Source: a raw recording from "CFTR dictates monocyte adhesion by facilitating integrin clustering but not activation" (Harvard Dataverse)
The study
The authors ask how CFTR, the channel mutated in cystic fibrosis, affects monocyte adhesion and the integrins involved. Flow-chamber recordings were made on three experiment days, with or without the chemokine CCL2 and with 0, 10 or 50 µM CFTR inhibitor.

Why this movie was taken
It is one of many fields recorded to compare these conditions, and was not chosen for what it shows. This field, from 2022-09-08, has no inhibitor and no CCL2 (the latter inferred from the folder label). Cell source is not recorded for this assay; other folders use human blood monocytes. The paper describes a chamber coated with P-selectin and ICAM-1. Greyscale is transmitted light with DIC-like relief; nothing is fluorescently labelled, so integrins cannot be seen. A dark band at the top appears to be the channel wall. Flow is right to left (inferred). 512 x 512 pixels, about 0.97 µm per pixel (inferred); 30 raw frames, 0.1 s apart (inferred), 0 to 2.9 s, without registration or shading correction. Shear stress and time since perfusion began are unknown. 'Adherence' names the assay, not each cell's behaviour.

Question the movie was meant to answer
Over about 3 s of flow, which cells stay in place, which move, and how?

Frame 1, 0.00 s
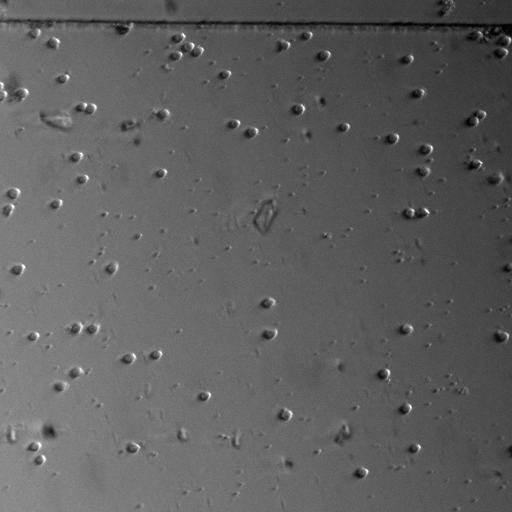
The cells filmed here, probably human blood monocytes, are being carried over a surface that stands in for inflamed vessel wall. In other work, PSGL-1 on the monocyte catches P-selectin through bonds that form and break quickly, so a captured cell rolls slowly. Firm arrest needs integrins to bind more strongly: LFA-1 and Mac-1 recognise ICAM-1, while VLA-4 mainly binds VCAM-1, which is not in the described coating. CCL2 normally signals through CCR2 to activate these integrins. With neither CCL2 nor CFTR inhibitor, this field shows baseline adhesion, against which a role for CFTR can be judged.

Several dozen cells have already reached the focal plane of the substrate, mostly singly, with a few touching pairs and small groups. Most are compact, round and roughly 10-13 µm across, without obvious flattening or a broad leading edge, so they have probably not spread much. Much smaller particles between them could be platelets or debris, and a few blurred bodies probably lie out of focus.

A round cell in focus could be arrested, rolling or briefly tethered, and one frame cannot separate these. Displacement along the inferred flow over the next 3 s will be the test, though even a stationary cell will not reveal which receptor holds it.

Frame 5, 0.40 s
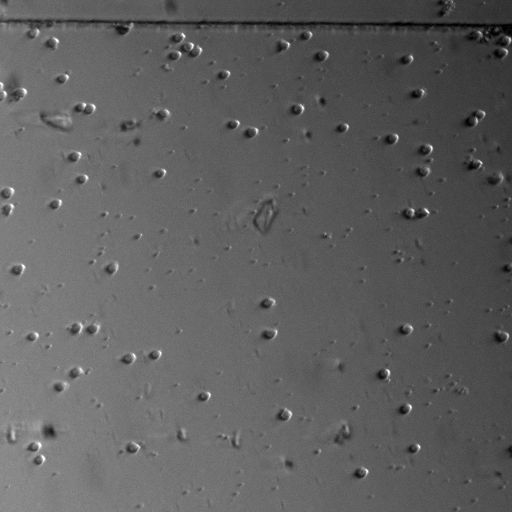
Selectin-like rolling now appears to coexist with much firmer holding in this field. The fastest cell, near the downstream edge, slides nearly 6 µm leftward over 0.4 s (roughly 14 µm/s) in fairly even steps, while its close neighbour barely advances. Several others creep the same way by only 1-2 µm, including a touching pair that moves as a unit. Nearly all the small particles and surface marks stay put, so this is cell movement, not stage drift, and it supports the inferred flow direction. One small particle in mid-field also creeps about 2 µm downstream; it could be a platelet or cell fragment held by similar weak bonds.

Slow movement close to the substrate fits P-selectin-PSGL-1 bonds breaking at the rear as new ones form ahead. Integrins may share the load: in neutrophils, selectin engagement can partly activate β2 integrins within sub-seconds without chemokine, and their binding to ICAM-1 slows rolling (PMC9692129). Rotation is not resolved and the shear is unknown. Many cells, especially farther from the channel wall, show no clear displacement. Without added CCL2, they may be held by baseline integrin-ICAM-1 binding, but dense selectin bonds, non-specific sticking or very slow rolling would look the same over 0.4 s.

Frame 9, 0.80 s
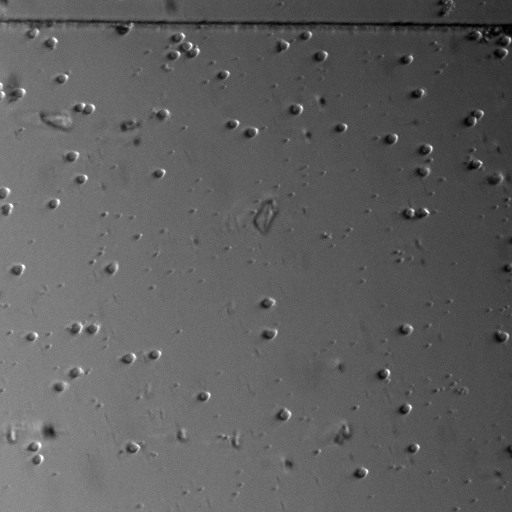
Rolling cells are changing speed individually, as expected if each is held by only a few short-lived bonds. The leading cell at the downstream edge slows sharply at first, to about 0.5 µm per 0.1 s, then speeds up again. It covers nearly 4 µm in 0.4 s, about two-thirds of its earlier pace, while its neighbour still hardly moves. Two single cells just upstream cover about 2 µm each, with more of it in the last 0.2 s. Because the flow presumably did not change between them, the difference probably lies in how many P-selectin-PSGL-1 bonds each has at that moment, though patchy coating could do the same.

Most other movers creep 1-2 µm or less. In the small group near the channel wall, one cell shifts about 2 µm while the cell at the other end barely moves, so the group is not moving as a rigid unit. Many cells farther from that wall have now held position for 0.8 s, which makes a brief tether pause less likely but does not establish integrin arrest.

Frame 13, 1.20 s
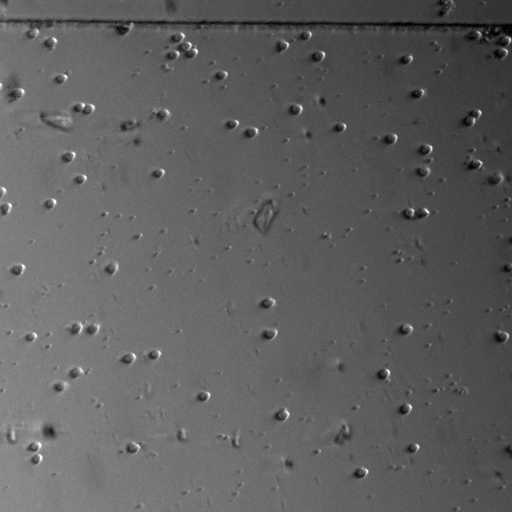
Rolling remains uneven from cell to cell, and its timing points to each cell's own bonds rather than a pulse in the flow. Two single cells near the downstream edge each advance about 3-4 µm in 0.4 s (roughly 8-9 µm/s). One covers most of that distance early and then slows, while the other moves fastest in the last 0.1 s. The former leader advances nearly 4 µm as it starts to leave the field, so it has not arrested.

A more abrupt loss of hold occurs at the downstream edge on the wall side. A cell already partly out of view creeps by less than 1 µm per 0.1 s until 0.90 s, then its trailing edge moves at least about 4 µm and is gone by 1.00 s, leaving only a faint trace. Its touching neighbour remains, so its last few load-bearing bonds probably failed; whether it is caught again lies outside the field. Patchy P-selectin, surface roughness or differences in cell shape could contribute to all this unevenness.

Farther upstream, a single cell near the channel wall travels about 2.5 µm, and a touching pair shifts 1-2 µm together. A cell well away from the wall also creeps about 1.5 µm, so slow motion is not confined to the wall side. Most cells there still hold position after 1.2 s, consistent with stronger adhesion even without added CCL2, though the receptor remains unknown.

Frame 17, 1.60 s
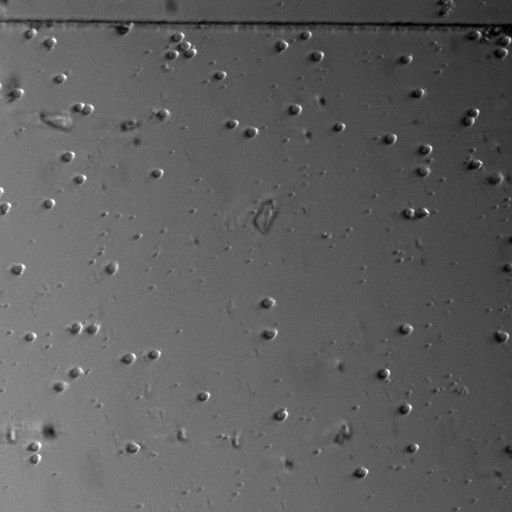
Most rolling cells now move a little more slowly than before, and the pace still differs from cell to cell, as expected when each hangs on its own small, changing set of bonds. The former leader, slipping out of view, is still the fastest at about 2.5 µm in 0.4 s (6 µm/s). A single cell beside the channel wall near the downstream edge stays almost still until about 1.40 s, then advances 2 µm, most of it in the last 0.1 s. The cell just behind it barely moves, so a brief pause probably gave way as that one cell's bonds broke. Many other movers cover only about 1 µm. Momentarily more P-selectin bonds per cell would explain the slower average, but a slight drop in flow is not excluded.

In a touching pair at the upstream end, one cell advances about 1.5 µm and its partner about 1 µm, so the pair pivots slightly. Both are rolling, with the partner perhaps a little better anchored and cell-cell contact keeping the two together.

Most cells farther from the wall have now stayed put for 1.6 s, as has a touching pair nearer mid-channel. A lasting hold, rather than a passing catch, looks increasingly likely, even without added CCL2.

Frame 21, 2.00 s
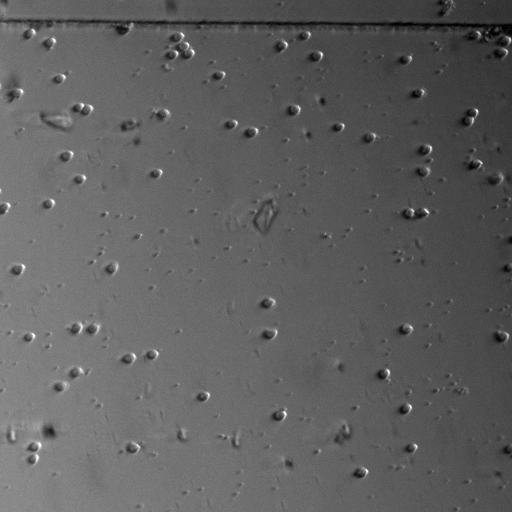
One slow roller has abruptly lost its hold on the surface. This single cell, in the upstream part of the field on the channel-wall side, has crept less than 3 µm in all until 1.90 s, then jumps nearly 20 µm downstream within 0.1 s. Its average of about 190 µm/s in that step is about ten times the fastest rolling step seen before. The last load-bearing bonds, probably few P-selectin-PSGL-1 links, likely broke faster than new ones formed, leaving the flow to carry it. Its neighbours do not jump, which argues against a flow pulse. Whether it has been recaptured cannot be judged from one position.

Between 1.60 and 1.80 s, a body that makes no visible stop crosses the field on the same side, probably a freely flowing cell. It appears as a faint streak that advances from the upstream to the downstream edge over three successive frames at about 2 mm/s. This directly supports the flow direction, and it shows how strongly even the rolling cells are braked by the surface.

Elsewhere rolling stays slow. A single cell away from the wall advances about 2 µm, as does one member of a touching pair near the downstream edge, while its partner hardly moves, so contact does not impose equal anchorage. Most cells farther from the wall still hold after 2 s, but the jump shows that slow motion alone does not guarantee secure adhesion.

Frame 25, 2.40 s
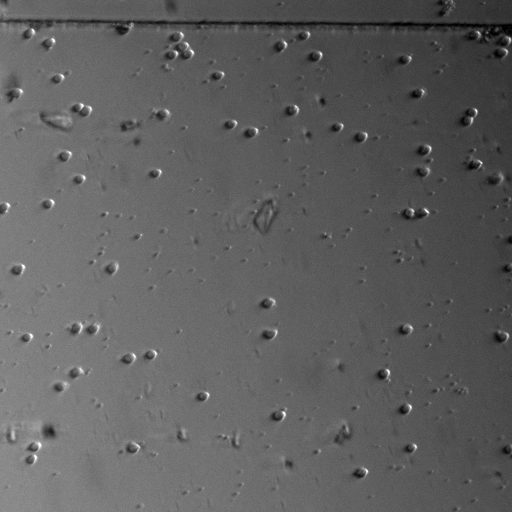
The cell that broke loose just before 2.00 s has been recaptured by the surface. It travels about 8 µm farther downstream over this interval, but each 0.1 s carries it only about half as far as the one before: roughly 4.5, 2, 1 and then 0.6 µm. Such braking suggests that new P-selectin-PSGL-1 bonds formed one after another until they could carry the load, returning the cell to slow rolling. Its rear looks briefly drawn out at 2.10 s beside a small surface particle it is leaving; a membrane tether might be helping to slow it, but overlap or motion blur could look the same. A firm integrin hold cannot be inferred from so short a pause.

Other rollers still creep about 1-2 µm, including the same mobile member of the downstream pair, whose partner again stays put. The cells that have held since the start remain in place, still consistent with firmer baseline adhesion.

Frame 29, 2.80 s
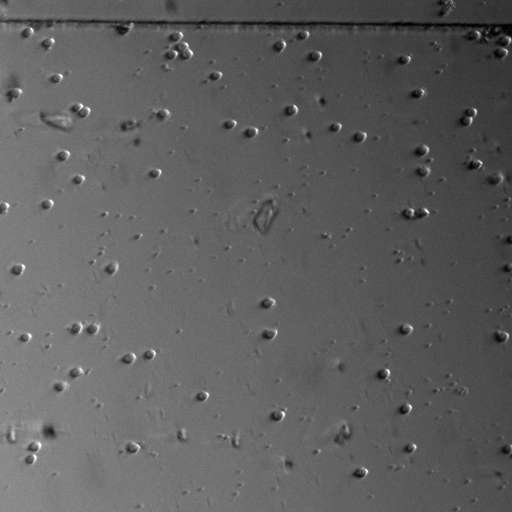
The cells have settled back into two behaviours, slow rolling and a longer hold, but one hold now gives way. A single cell in the upstream part on the channel-wall side, which had moved little more than 1 µm until 2.40 s, becomes the fastest, advancing about 2.5 µm in 0.4 s (roughly 6 µm/s). It does not break loose, so a few of its bonds probably failed while others still carry the load. Another single cell nearer the wall covers about 2 µm, and many others creep 1-2 µm or less, as expected if P-selectin-PSGL-1 bonds are replaced about as fast as they break.

Most rollers still lie on the wall side, while most cells farther away have not visibly moved in 2.8 s. Shear normally falls close to a side wall, so stronger flow there is an unlikely explanation; sparser coating, or fewer bonds per cell, could be one. Two neighbours away from the wall still differ, one creeping about 1 µm while the other stays put, so adhesion also varies from cell to cell.

Lasting holds therefore occur without added CCL2, but integrin-ICAM-1 binding remains only a candidate.

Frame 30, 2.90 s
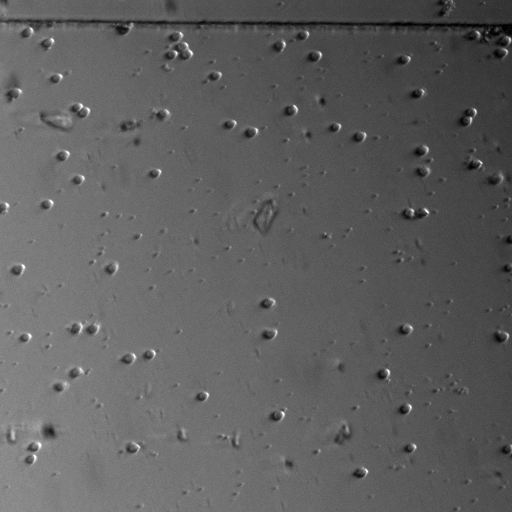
In this last 0.1 s the cells stay on the surface with no clear new event. Rolling cells on the channel-wall side shift by about half a micrometre at most, as expected at their earlier creep of a few µm/s, and no cell breaks loose or visibly flattens.

Over 2.9 s, the field therefore shows slow, uneven rolling, one release followed by recapture, and many lasting holds, mostly farther from the wall. Bonds that turn over quickly, probably P-selectin-PSGL-1, would explain the first two. A cell that shows no displacement throughout probably moves at less than about 0.3 µm/s, so it is arrested on this timescale or rolling extremely slowly.

Such holds form without added CCL2, but integrin-ICAM-1 binding, dense selectin bonds and non-specific sticking all remain possible. Blocking antibodies could separate them, and CFTR's role can only be judged against the inhibitor fields.

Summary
These cells, probably monocytes, are held under flow by bonds that cannot be seen here. P-selectin-PSGL-1 bonds form and break quickly and give rolling, while activated integrins binding ICAM-1 can give firm arrest. The two need not act separately: in neutrophils, selectin engagement alone can partly activate β2 integrins, which slow rolling on ICAM-1 (PMC9692129). Throughout 0-2.9 s, the field shows rolling and holding without added CCL2. Rollers average mostly 0.5-4 µm/s, with brief bursts of 5-10 µm/s or more, and their speeds change independently. This fits small, changing sets of bonds better than shared flow pulses. The fastest early roller starts near 14 µm/s, slows, and has left the field by about 2.1 s. A freely flowing body, probably a cell, crosses at about 2 mm/s between 1.60 and 1.80 s, so adhesion slows even the rollers several hundredfold.

One roller breaks loose between 1.90 and 2.00 s, jumps nearly 20 µm, then brakes to a creep by about 2.4 s, so new bonds probably recaptured it. Another, at the downstream edge, slips abruptly out of view between 0.90 and 1.00 s. Two touching wall-side pairs pivot as they roll, perhaps because their members are unequally anchored, and a downstream pair comprises one roller and one held cell. Many other cells hold position throughout and remain rounded.

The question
The movie answers this partly. Comparing 0.00, 0.80, 1.60, 2.40 and 2.90 s, most cells on the channel-wall side (about three in four) move slowly downstream, typically by 2-12 µm in total. Most cells farther away (about two in three) stay within 1 µm of their starting place, with exceptions on both sides. Movement is mainly uneven creeping, with one release and recapture and one abrupt slip out of the field: the 2.00 s frame shows the jump, and 2.10-2.40 s the braking.

Which cells move is clear. How they move is less so, because rotation is unresolved and rolling cannot be strictly separated from sliding. Three seconds also cannot separate firm arrest from extremely slow rolling, identify receptors, or show any effect of CFTR.

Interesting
1. Rolling is concentrated within roughly 200 µm of the wall, and holding beyond it. The pattern is clear in this field, but its cause is unknown. The channel appears only about 0.5 mm wide in other fields of that day, so the held cells probably extend from mid-channel toward the opposite wall, and distance from a wall alone does not explain them. One other untreated field shows a similar bias toward rolling along one side, but another has rollers near both sides. Uneven ligand coating is one guess. Staining P-selectin and ICAM-1 and mapping cell speed across other fields would test it. If coating is responsible, field position could confound comparisons between conditions.

2. One upstream wall-side cell moves only about 1 µm in the first 2.2 s, then advances about 3 µm more by 2.90 s. A hold can therefore give way to rolling, perhaps as a few load-bearing bonds fail. The movement is fairly certain, the mechanism is not. Longer recordings with integrin- or P-selectin-blocking antibodies would test it.

3. One small particle in mid-field creeps about 14 µm downstream, at a steady 5 µm/s, while its neighbour stays put. It could be a platelet or cell fragment rolling on P-selectin, but its identity is uncertain. CD41 labelling and PSGL-1 blockade would test this.

